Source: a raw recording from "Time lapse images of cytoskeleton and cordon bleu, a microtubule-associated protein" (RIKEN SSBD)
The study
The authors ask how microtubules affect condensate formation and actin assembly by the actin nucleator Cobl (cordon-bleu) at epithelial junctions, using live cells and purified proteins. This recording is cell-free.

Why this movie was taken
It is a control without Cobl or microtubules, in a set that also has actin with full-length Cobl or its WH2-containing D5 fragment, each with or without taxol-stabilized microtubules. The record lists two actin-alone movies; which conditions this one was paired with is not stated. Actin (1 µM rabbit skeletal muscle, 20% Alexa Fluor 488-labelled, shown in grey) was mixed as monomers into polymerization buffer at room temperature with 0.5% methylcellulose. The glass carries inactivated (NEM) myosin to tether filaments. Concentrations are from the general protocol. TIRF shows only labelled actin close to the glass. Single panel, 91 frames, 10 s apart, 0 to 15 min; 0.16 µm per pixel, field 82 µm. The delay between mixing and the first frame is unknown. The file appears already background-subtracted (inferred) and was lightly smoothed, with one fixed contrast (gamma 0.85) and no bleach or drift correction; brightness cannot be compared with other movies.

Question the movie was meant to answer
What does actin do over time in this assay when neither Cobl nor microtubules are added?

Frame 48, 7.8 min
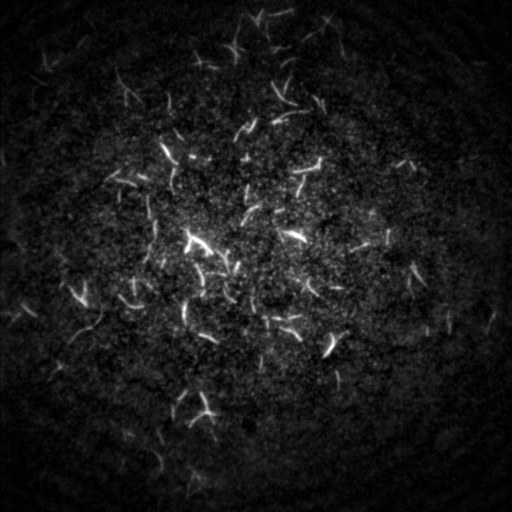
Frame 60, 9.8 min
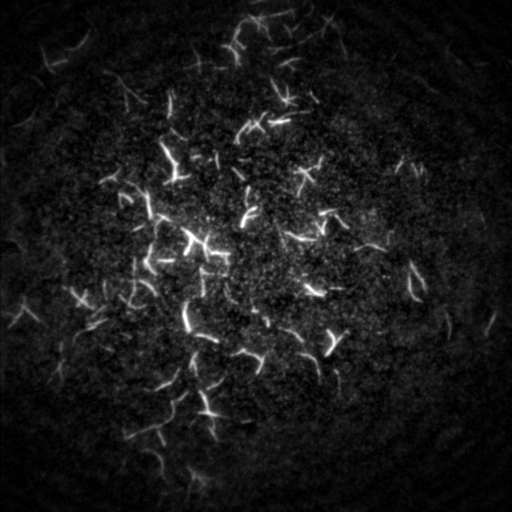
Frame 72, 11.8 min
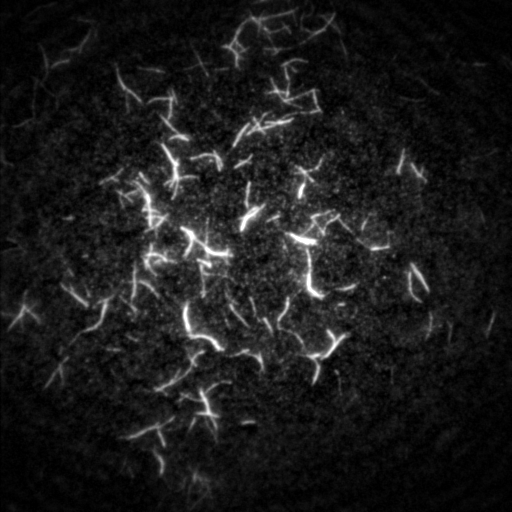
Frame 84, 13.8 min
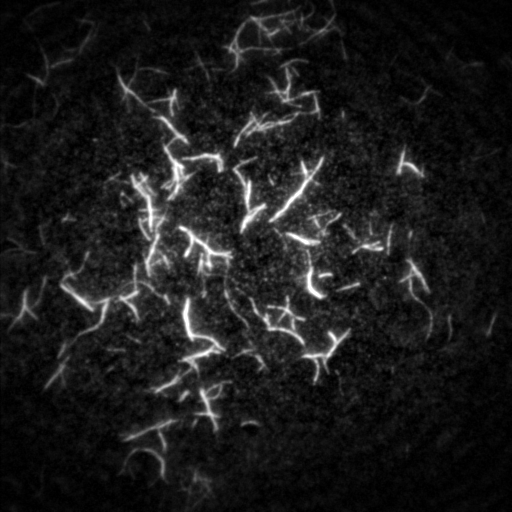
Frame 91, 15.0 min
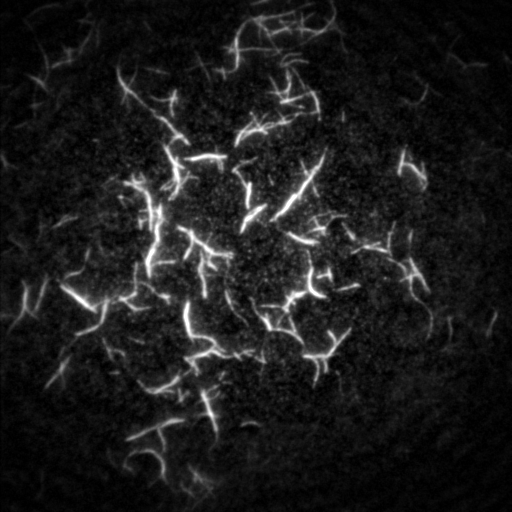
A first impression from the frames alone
Newcomers join held actin while lit glass stays empty. Frames: length gain falls from about 140 to about 20 µm per minute, groups fall from about 100 to 65 to 70, yet polymer signal keeps rising, and a patch roughly 8 to 10 µm wide right of the V stays nearly empty in the well-lit centre. From the notes, about two thirds of new pieces after 9 min lay within about a micrometre of older ones against about 40% for random placing. Inference: glass tether sites may be scarce or used up, so held filaments become the better landing place through crowding-driven attraction. Patchy myosin or a patchy coating would give the same map. If this is right, covered length saturates for surface reasons and understates assembly.

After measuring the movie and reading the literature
Actin is held mostly where glass looked dark
In two recordings of actin alone, 112 of 136 lasting new filaments appeared where the glass already looked darker than its surroundings before any filament arrived, so much of the clustering looks like uneven glass, although what the dark streaks are was not tested.

Two tests could not be run: myosin was not imaged, and no files from before background subtraction exist here. The cause of the pattern is therefore untested.

The first reader saw new actin joining held filaments while well-lit glass stayed empty, and suggested that tethers run out so held filaments become the better landing place. Part of this is there. Length gain slows, signal keeps rising, and signal per length rises about 30% between frames 61 and 91. The patch right of the V stays almost empty, but it is no bigger than chance gives (p=0.94), and the quoted length and group numbers were not reproduced.

New pieces do lie near older ones more than random placing gives. The excess is clearest before 9 minutes (21 of 58 within 1.5 µm, 13.8 expected locally). Later it is not significant (12 of 25, 10.1 expected). Running out of tethers predicts the reverse order. Landings far from actin do become rarer here, which fits that idea, but on few events and not in control 2.

A better predictor exists before any filament is visible. Averaged frames 1-9 show dark streaks. Of persistent landings, 75 of 93 here and 37 of 43 in control 2 fall on glass darker than its local surroundings, including 38 of 49 after 9 minutes. Held areas are far darker than shifted controls. It is a bias only: 79% and 89% of the darkest fifth of the glass is never held, and 24 landings were not on darker glass. The texture also fades over the movie.

Background subtraction could have printed a ghost of later filaments into early frames. In this movie a camera-fixed ghost is excluded: filaments match early darkness at a (3,3) px offset, as glass drift predicts, in all resamples away from zero, while an injected ghost gives zero. Subtraction after registration is not excluded, and control 2 drifts too little to decide. So the artefact test stands on one movie.

The link is missing in full-length Cobl (68 of 139) and D5 (82 of 181), slightly reversed in full-length with microtubules and weak in D5 with microtubules. Coating, denser filaments or Cobl itself could explain this.

I conclude that uneven glass, the reader's own alternative, is the best explanation for two actin-alone movies. An early short-range excess survives adjustment for darkness (0.98±0.25), so crowding-driven bundling, known at this methylcellulose level, may add to it. Covered length here probably reflects the surface partly (inference). The source paper could not be read.

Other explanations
Rivals 2 and 5 can coexist with the main explanation, so the figures do not sum to 100.

1. Held filaments become the better landing place as tethers run out (about 8%). For: thickening; landing rate on glass over 4 µm from actin drops from 2.98 to 0.95-1.65 per 1000 µm² per min after frame 45, from 2-12 events per bin. Against: the local near excess is early and not significant late; near-landing rate falls 27, 15, 7, 5, 6; far rate does not fall in control 2.

2. Short-range recruitment added to the surface map (about 40%). For: near term after adjusting for darkness 0.98±0.25, n=93; before 9 min 1.16±0.29 here and 1.45±0.73 in control 2 (n=18). Against: after 9 min 0.61±0.48 and -0.39±0.71. Dim parts of one filament or fine coating detail would look the same.

3. Ghost printed into early frames by background subtraction (about 12%; about 5% in this movie alone, more in control 2). Against here: a check offset and a check, where the offset changes with the early block used; the fit to frames 46-52 was weak and off. For: narrow, graded shape; early deficit and later gain correlate among held pixels (0.55, 0.54), but equally far from filaments (0.55, 0.68), and that measure shares the early frames, so it decides nothing. Subtraction in registered coordinates is not excluded.

4. Detection favours dark background (about 5%). Against: no such bias in 2 of 2 Cobl movies counted the same way.

5. The empty patch is chance: consistent (p=0.94). Its low share of dark glass, 7.7% against 19%, is not significant (p=0.11).

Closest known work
Nearest opened: PMC3281059 (passages): TIRF actin in NEM-myosin-coated flow cells with 0.25% methylcellulose; bundling discussed as depletion by methylcellulose plus magnesium. Same: surface, crowding agent, bundling. Differs: no landing positions, coating pattern or pre-filament texture in the passages read.

PMC2443286 (opened, passages): methylcellulose bundles 9.5 µM actin above 0.2%, bundle network at 0.5%. Same: agent and concentration. Differs: bulk, no glass map.

PMC10216264 (opened, passages): crowders and elongation in TIRF, below bundling. Differs: rates, not positions.

PMC6494787, PMC5524339 (not opened, abstracts only): actin on myosin-coated surfaces.

That filaments stay where tethers are is general knowledge. What may be left as new is small: pre-filament background in the actin channel partly predicts holding sites, in 2 movies. Not found in the searches made.

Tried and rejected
An unsupported argument broke a drift check, redone; a check was a syntax error. The locally scaled threshold favoured the dim edge; a global one followed, whose lowest setting gave 59 µm of false length in empty frames and was dropped. Uniform empty-disc null replaced by one keeping radial density. Patch occupancy includes a false frame-1 detection. The first ghost test in a check was circular, since its time mean had the early frames subtracted, and its (0,0) offsets are discarded; its late-frame version gave (3,4) px here, 0 of 40 within 1 px, and was undecided in control 2. A check is the corrected test. In D5 and full-length Cobl 79% of landings last one frame, so landing tests use pieces kept two frames or more.

